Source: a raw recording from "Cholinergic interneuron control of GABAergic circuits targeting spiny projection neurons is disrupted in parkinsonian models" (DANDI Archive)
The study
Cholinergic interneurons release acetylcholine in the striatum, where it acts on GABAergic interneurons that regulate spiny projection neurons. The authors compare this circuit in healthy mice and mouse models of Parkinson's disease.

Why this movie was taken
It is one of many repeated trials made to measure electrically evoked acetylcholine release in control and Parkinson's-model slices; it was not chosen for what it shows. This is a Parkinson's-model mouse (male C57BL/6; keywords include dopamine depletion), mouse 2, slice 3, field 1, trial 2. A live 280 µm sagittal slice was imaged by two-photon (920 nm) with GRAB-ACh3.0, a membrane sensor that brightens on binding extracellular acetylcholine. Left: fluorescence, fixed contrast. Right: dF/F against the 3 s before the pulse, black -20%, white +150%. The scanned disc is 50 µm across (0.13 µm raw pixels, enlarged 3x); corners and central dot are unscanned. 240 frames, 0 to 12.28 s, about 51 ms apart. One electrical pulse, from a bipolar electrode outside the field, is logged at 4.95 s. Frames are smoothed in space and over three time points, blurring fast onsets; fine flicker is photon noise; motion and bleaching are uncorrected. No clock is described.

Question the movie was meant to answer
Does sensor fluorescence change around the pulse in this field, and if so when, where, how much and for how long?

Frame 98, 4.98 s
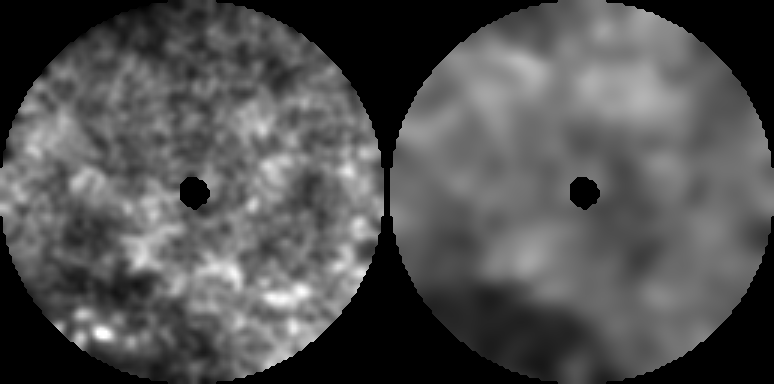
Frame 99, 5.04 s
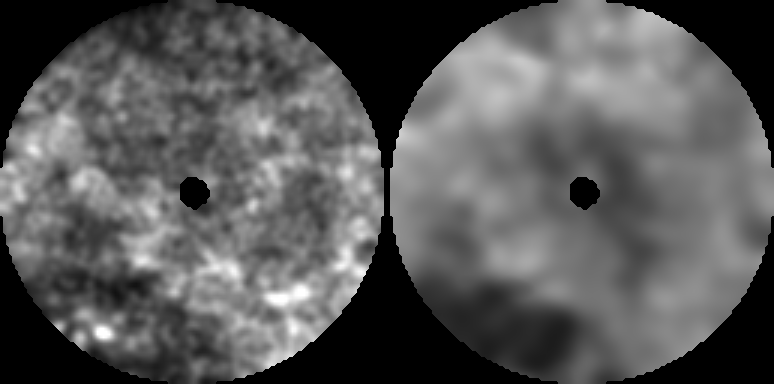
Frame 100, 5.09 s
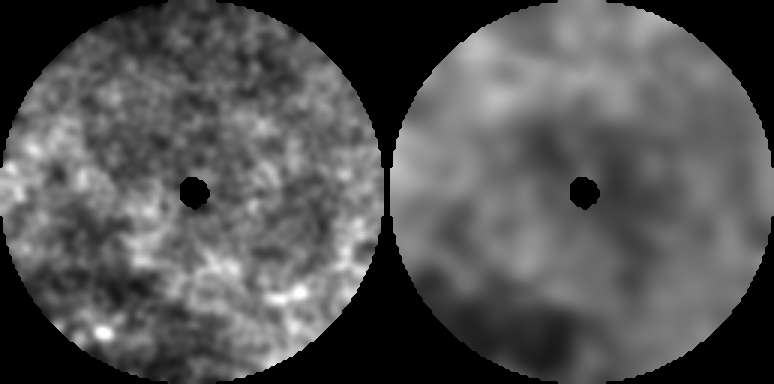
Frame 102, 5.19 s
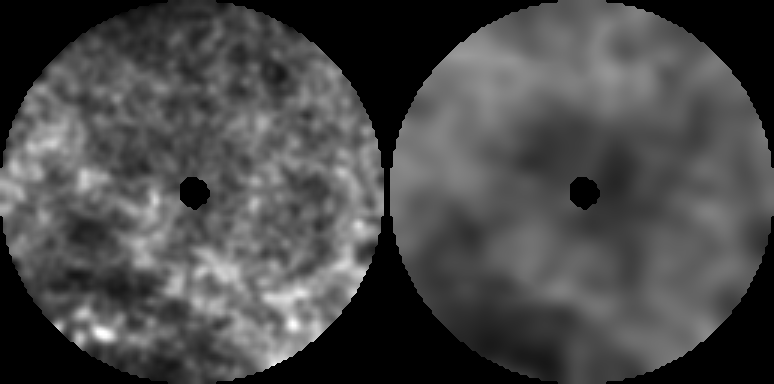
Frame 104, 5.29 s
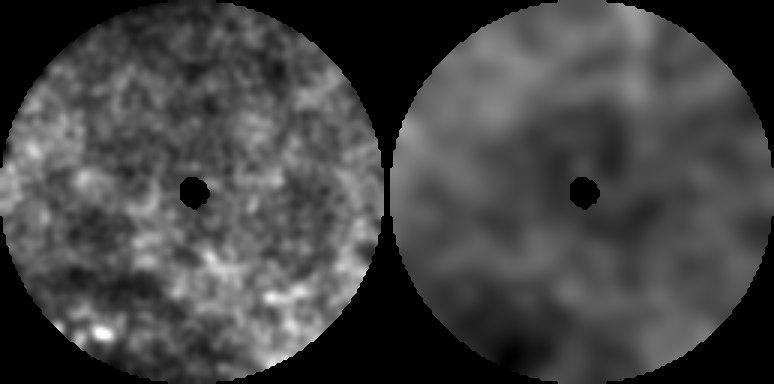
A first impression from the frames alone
A release domain that responds most strongly and lets go most slowly. Frames: this margin reaches about 90-100% dF/F at 5.04 s. It still averages about 20-30% near 5.7-6.2 s, when tissue around the centre is close to zero, and keeps a residue of about 5-10% to roughly 7.4 s. The step down toward the centre spans only a few micrometres at the peak and stays in place as individual patches come and go. Known: acetylcholinesterase and diffusion normally clear acetylcholine quickly, and the same sensor decays faster in the other slices compared. Inference: local clearance may be weak, release may be prolonged (dopamine depletion weakens M4 autoreceptor restraint in other work), or sensor behaviour may differ between cells. Because the tissue is dim at rest, a small focus change or a background offset would also be magnified in dF/F.

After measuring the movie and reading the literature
Acetylcholine signal fades unevenly across one field
After one electrical pulse, the acetylcholine sensor signal in the upper-left rim of a 50-micrometre field rose nearly twice as high as near the centre and faded about 1.8 times more slowly, but other parts of the rim were equally slow, only one trial could be checked, and the cause is untested.

The decisive tests, repeat trials of this field, an acetylcholine puff, drugs and an axial-motion check, could not be run, so the cause is untested. What is seen comes from one trial.

One pulse raised acetylcholine-sensor fluorescence across most of this striatal field, unevenly in size and time. The upper-left rim, dim at rest, peaked at 0.86 dF/F; tissue near the centre reached 0.46. The rim's time constant was 0.73 s against 0.40 s, ratio 1.8 (1.57-2.08). Alternate late frames give the same map (r 0.93), while baseline frames give -0.05.

It is not one domain that is both strongest and slowest. Five of seven responsive rim sectors are equally slow, including the bright lower right and the weak lower left. Six of eight upper-left tiles are slower than the field median, but so are five of six lower-right tiles, and the slowest tile lies in the central zone. Below dF/F 0.25 the rim no longer decays slowest, and the residue after 6.3 s is a similar fraction of peak in most regions. The firm difference lies at about 5.3-6.2 s. The field is also slow as a whole compared with the five others.

Uneven decay exceeds noise at p<0.001 in two of five other movies, the neighbouring field of this slice and one from another mouse, whose spread of time constants equals this one's. It is borderline in a third and absent in two, including the single, noisier control. No disease effect can be read from this.

Background offset cancels in normalised decay. Smoothing and excerpting act equally everywhere. A spiral-scan artefact should recur and does not do so consistently. Saturation with one clearance rate fails for rim against centre: 0.92 s against 0.46 s from dF/F 0.40 to 0.13; it is not excluded for rim against mid-zone or lower right. Two rivals remain serious. Sensor behaviour may differ between cells. And the late rim signal is diffuse, so out-of-focus light or axial movement may contribute; the neighbouring field, also uneven, visibly shifts after the pulse.

Inference: a local difference in release or removal is the likeliest single reading, at about 45%. Blocking acetylcholinesterase lengthens this sensor's decay (PMC13449880) and the enzyme is uneven between striatal compartments (PMC8878708), but neither was measured here.

The source paper averages fields; the passages read map no decay. The nearest paper, PMC12711930, shows heterogeneous timing at 50 um tiles in behaving mice. What is left is finer unevenness of decay after one pulse, pending this field's other trials.

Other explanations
1. Sensor differences between cells (expression, buffering, saturation, unbinding), about 25%. For: weak peak-late correlation; similar late taus outside the centre. Against: simple buffering makes bright tissue slow, yet the upper left is dim; higher-peak fields are faster. Not excluded.
2. Axial movement after the pulse or out-of-focus light, about 22%. For: the neighbouring field of this slice shifts about 0.6 um laterally and relaxes over about a second, and it is the other strongly uneven field; at 5.8-6.2 s rim texture gain is 1.01 although mean dF/F is 0.25, while the right rim scales 1.20. Against: main shifts only 0.06-0.08 um laterally, predicting about 0.3% dF/F; rim texture correlation 0.876 against 0.896-0.918 at baseline; bright spots within about 5%, but they lie elsewhere; motion correction does not remove the neighbour's slow sector (0.45 against 0.29-0.34 s). Axial movement not measured.
3. Spiral-scan radial artefact, about 4%. For: in main, peak rises with radius (rho 0.46) and the centre is among the fastest. Against: no consistent radial gradient in the five others, and centre and rim agree in three of them.
4. Background offset or dim-pixel inflation, about 2% for decay: a constant offset cancels in normalised decay; it may inflate the peak ratio.
5. Distance to the electrode (about 150 um dorsal): could add amplitude; orientation unknown.
6. Dopamine depletion: not testable here. Unevenness appears in 3 of 5 Parkinson's-model fields at p<0.001 and 0 of 1 control, which is too few and too noisy a control.

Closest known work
Nearest: PMC12711930 (opened): two-photon striatal acetylcholine in behaving mice with heterogeneous, temporally distinct signals in about 50 x 50 um tiles called microdomains. Same: non-uniform acetylcholine timing in dorsal striatum. Differs: behaviour, iAChSnFR, tiles as large as this whole field, no decay map in the passages read. What is left as new: a decay difference inside one 50 um field after a single pulse, in one trial.
- PMC13449880 (opened): GRAB-ACh3.0 striatal slices; inhibiting acetylcholinesterase lengthens single-pulse decay without changing peak. No sub-field map seen.
- PMC8878708 (opened): review and model; uneven acetylcholinesterase between patch and matrix. Not a measurement of decay.
- PMC10272411 (opened): cites Zhu et al. 2020 for about 0.75 um spread at release sites; Zhu not opened.
- PMC11578179 (opened): acetylcholinesterase clearance tested after dopamine loss by electrophysiology.
- PMC13320840 (source, opened): field averages.

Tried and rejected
- Radial scan artefact: radial profiles in six movies; not shared.
- Bleaching and baseline: four baselines; the 5.3-6.2 s difference survives, the later residue loses clear regional specificity.
- Lateral motion: too small in main; neighbour field corrected and refitted.
- Temporal or spatial smoothing and frame excerpting: the 1-2-1 filter, applied equally everywhere, spans about 0.15 s and cannot create a 0.3 s regional difference in tau; spatial smoothing would reduce, not create, differences. Saturated left-panel values are 0.06% at peak. Inference from the stated processing.
- Single clearance rate with saturation: disagrees for rim against centre, but not clearly for rim against mid-zone or lower right.
- Uniqueness of the field: rejected by; similar spread in 2 of 5 others.
- Low-threshold fits are unstable in noisy movies (control 2.24 +/- 0.34).
- Bootstrap noise comes from pre-pulse frames, so intervals and chi2 omit model misfit and slow drift and are optimistic.

